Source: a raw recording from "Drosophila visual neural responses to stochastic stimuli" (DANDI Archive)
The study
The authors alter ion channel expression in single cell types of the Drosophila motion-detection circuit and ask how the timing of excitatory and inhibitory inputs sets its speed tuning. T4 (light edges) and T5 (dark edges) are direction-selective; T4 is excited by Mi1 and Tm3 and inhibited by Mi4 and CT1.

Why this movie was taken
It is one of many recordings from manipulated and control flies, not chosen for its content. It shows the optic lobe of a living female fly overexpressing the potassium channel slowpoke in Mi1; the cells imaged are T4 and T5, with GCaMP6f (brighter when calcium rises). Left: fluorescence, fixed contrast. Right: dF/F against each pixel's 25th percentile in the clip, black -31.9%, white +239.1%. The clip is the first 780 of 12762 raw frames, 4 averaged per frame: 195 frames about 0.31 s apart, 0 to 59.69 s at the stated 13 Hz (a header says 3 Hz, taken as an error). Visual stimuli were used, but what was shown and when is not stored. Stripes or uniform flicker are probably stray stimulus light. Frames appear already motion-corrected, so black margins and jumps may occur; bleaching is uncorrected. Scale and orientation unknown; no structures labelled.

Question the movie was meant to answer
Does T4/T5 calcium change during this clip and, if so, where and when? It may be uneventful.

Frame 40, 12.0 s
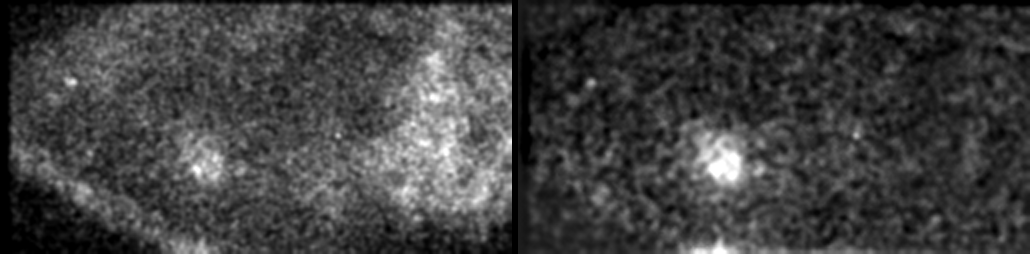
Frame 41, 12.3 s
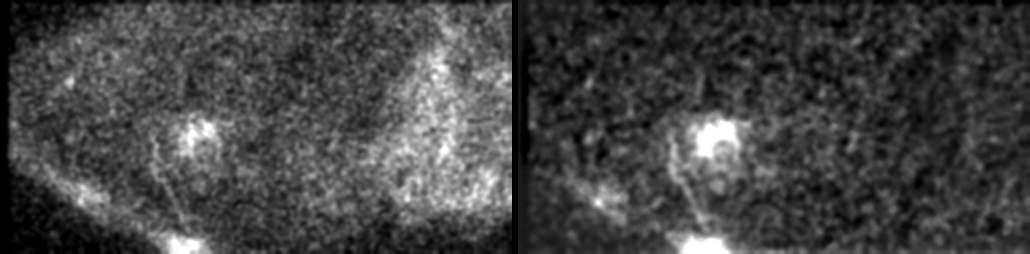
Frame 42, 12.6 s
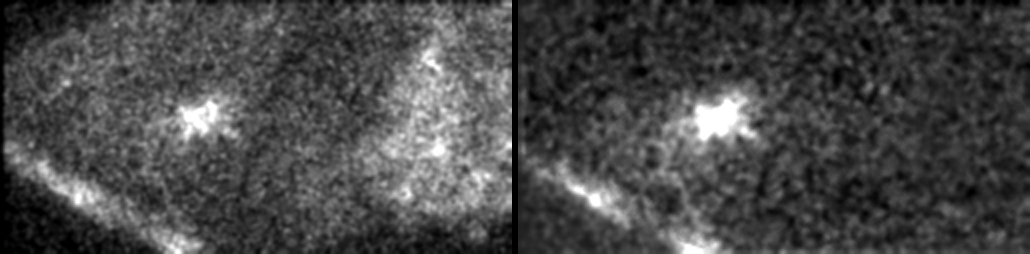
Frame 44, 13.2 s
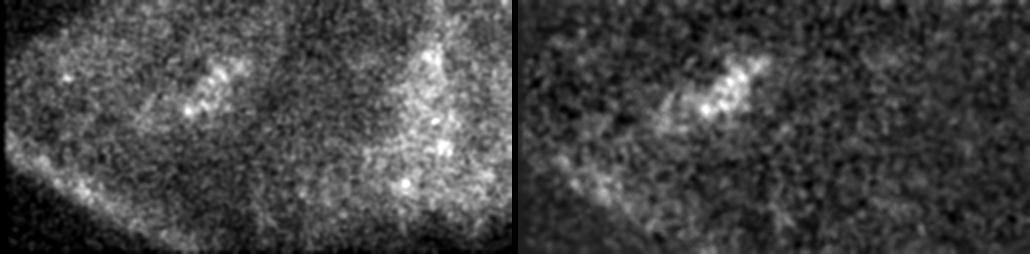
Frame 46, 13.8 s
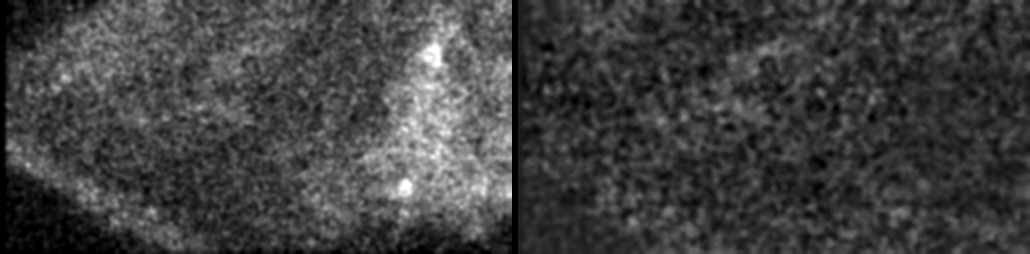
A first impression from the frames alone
Opposite travel directions occupy adjacent, separate lanes for both light and dark edges. At matched depth, the two away-from-margin sweeps (12 and 24 s) are centred farther from the bright band than the two toward-margin sweeps (34 and 46 s). The lane follows direction and not polarity. In other work T4 and T5 axons sort by preferred direction into adjacent lobula plate layers, so these lanes are probably two layers. This gives an anatomical anchor to an unlabelled recording.

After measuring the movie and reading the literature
Opposite motion directions light adjacent fly brain strips
In this fly, responses to motion one way fill one thin strip of tissue and responses to motion the other way fill the strip beside it, for bright and dark edges alike, which fits the known direction layers of the fly's motion centre, although no layer marker was available to prove it.

What cannot be tested comes first. The recording has no layer marker, no stored stimulus direction and one complete sweep per condition. That the strips are lobula plate layers is therefore inferred; that two strips exist and follow direction is measured.

T4 and T5 cells report moving light and dark edges, and their axons are known to sort by preferred direction into four lobula plate layers. Four complete sweeps cross the dim neuropil. Those at 12 and 24 s leave the lower margin; those at 34 and 46 s approach it. All 4 keep to the strip set by direction: in 23 of 24 sweep-by-depth cells the expected strip is brighter, the exception being where one lane curves inward. Opposite directions lie 19-21 pixels apart, the same direction with other polarity under 2. Brain movement is about 1 pixel, at most 3.3, and the unregistered movie agrees. Eight of eight quiet windows are weak and scattered.

Polarity comes from stray light. The darkest pixels brighten at 12 s, darken at 24 s and repeat at 34 and 46 s, in 6 of 6 movies. Inside the lanes, maps agree across polarity (r 0.72, 0.79) and not across direction (0.09, 0.13).

Could processing create this? Averaging four frames and the calcium decay smear along the path, not sideways. A maximum projection favours bright moments, but the mean projection keeps the result inside the lanes (0.60, 0.57 against 0.14, 0.18). Saturation in the lane boxes is at most 0.22% of pixels. The excerpt limits repeats to one per condition.

Several measurements go against a broader claim. Over the whole field, the mean projection favours polarity in 3 of 6 movies, this one included, because patches outside the lanes follow polarity. Those patches overlap for the two directions, as T5 dendrites would, but are not purely dark-driven. The direction-index test did not beat its null here or in other3. The lane boxes were hand-drawn.

Four of five other movies, including both controls opened, repeat direction-not-polarity within the lanes. The fifth has no usable dark response. Support from other3 is weaker, since its row offsets are inconsistent, and in one control the order of strips is reversed, so 'farther from the bright band' is not general. Slowpoke in Mi1 is not the cause.

The source paper was unreadable. The rule is stated in PMC5582866, imaged in PMC5047565 and detailed with ON and OFF edges in PMC8769539. I judge the layer reading about 90% likely. No new biology remains; the use of stray light and strip position to annotate unlabelled recordings is a practical aid.

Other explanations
1. Brain movement or registration: rejected here; shifts of 1-3 px against about 20 px, same result unregistered. 1%.
2. Calcium lag or 4-frame averaging: these smear a response along its path and could blur the strips together, but would not move it sideways to opposite sides at the same depth in 23 of 24 cells. 2%.
3. Strips set by polarity (T4 against T5): rejected inside the lane box; true of patches outside it. Under 1%.
4. Edges of opposite direction exciting different columns of a single layer: not directly tested, since screen position is not stored. Both strips respond at the same depths (rows 40-89) with a constant offset, which makes it unlikely. 4%.
5. Slowpoke overexpression in Mi1: not needed, seen in 2 of 2 control movies opened.
6. Dendrite and axon compartments instead of two axon layers: compartments are unlabelled, but both strips answer both polarities, which T4-only or T5-only dendrites would not. 3%.

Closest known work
Nearest, opened (passages): PMC5582866. It states that T4 (ON) and T5 (OFF) project by preferred direction into one of four lobula plate layers (1 front-to-back, 2 back-to-front, 3 upward, 4 downward), citing Maisak et al. 2013. Same: direction sets the layer, ON and OFF share it, opposite directions adjoin. Differs: known stimuli and named layers.
Opened (passages): PMC5047565, calcium imaging of T4/T5 terminals active in specific sublayers for four cardinal directions; gratings, so no light/dark separation.
Opened (passages): PMC8769539, GCaMP6f in T4/T5 terminals with ON and OFF edges in eight directions, tuning by layer; same indicator and edges, more detailed.
Not opened: Maisak et al. 2013, known through these citations.
Left as new: no biology; only the use of stray light and strip position to recover edge polarity and relative direction from unlabelled recordings.

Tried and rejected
Phase-correlation registration failed on an unsupported option; plain cross-correlation used instead. Row centroids were too sparse in other2 at 12 s and inconsistent in other3. The direction-index shift null was not beaten in main (0.66 vs 0.79) or other3 (0.69 vs 0.70), but was in other2 (0.76 vs 0.57), other4 (0.98 vs 0.31, only 31 shifts) and other6 (0.77 vs 0.51); other5 had no usable pixels. Without a box, same-direction maps still lead in 6 of 6 movies by maximum projection but in only 3 of 6 by mean projection. Saturated pixels make up at most 0.22% of the lane boxes, and no main-movie frames are duplicated. The clip ends as a fifth sweep starts in line with the 12 s sweep (frames 193-195, y 110 to 89, x 132 to 107), too short to count. Naming the layer pair was abandoned.

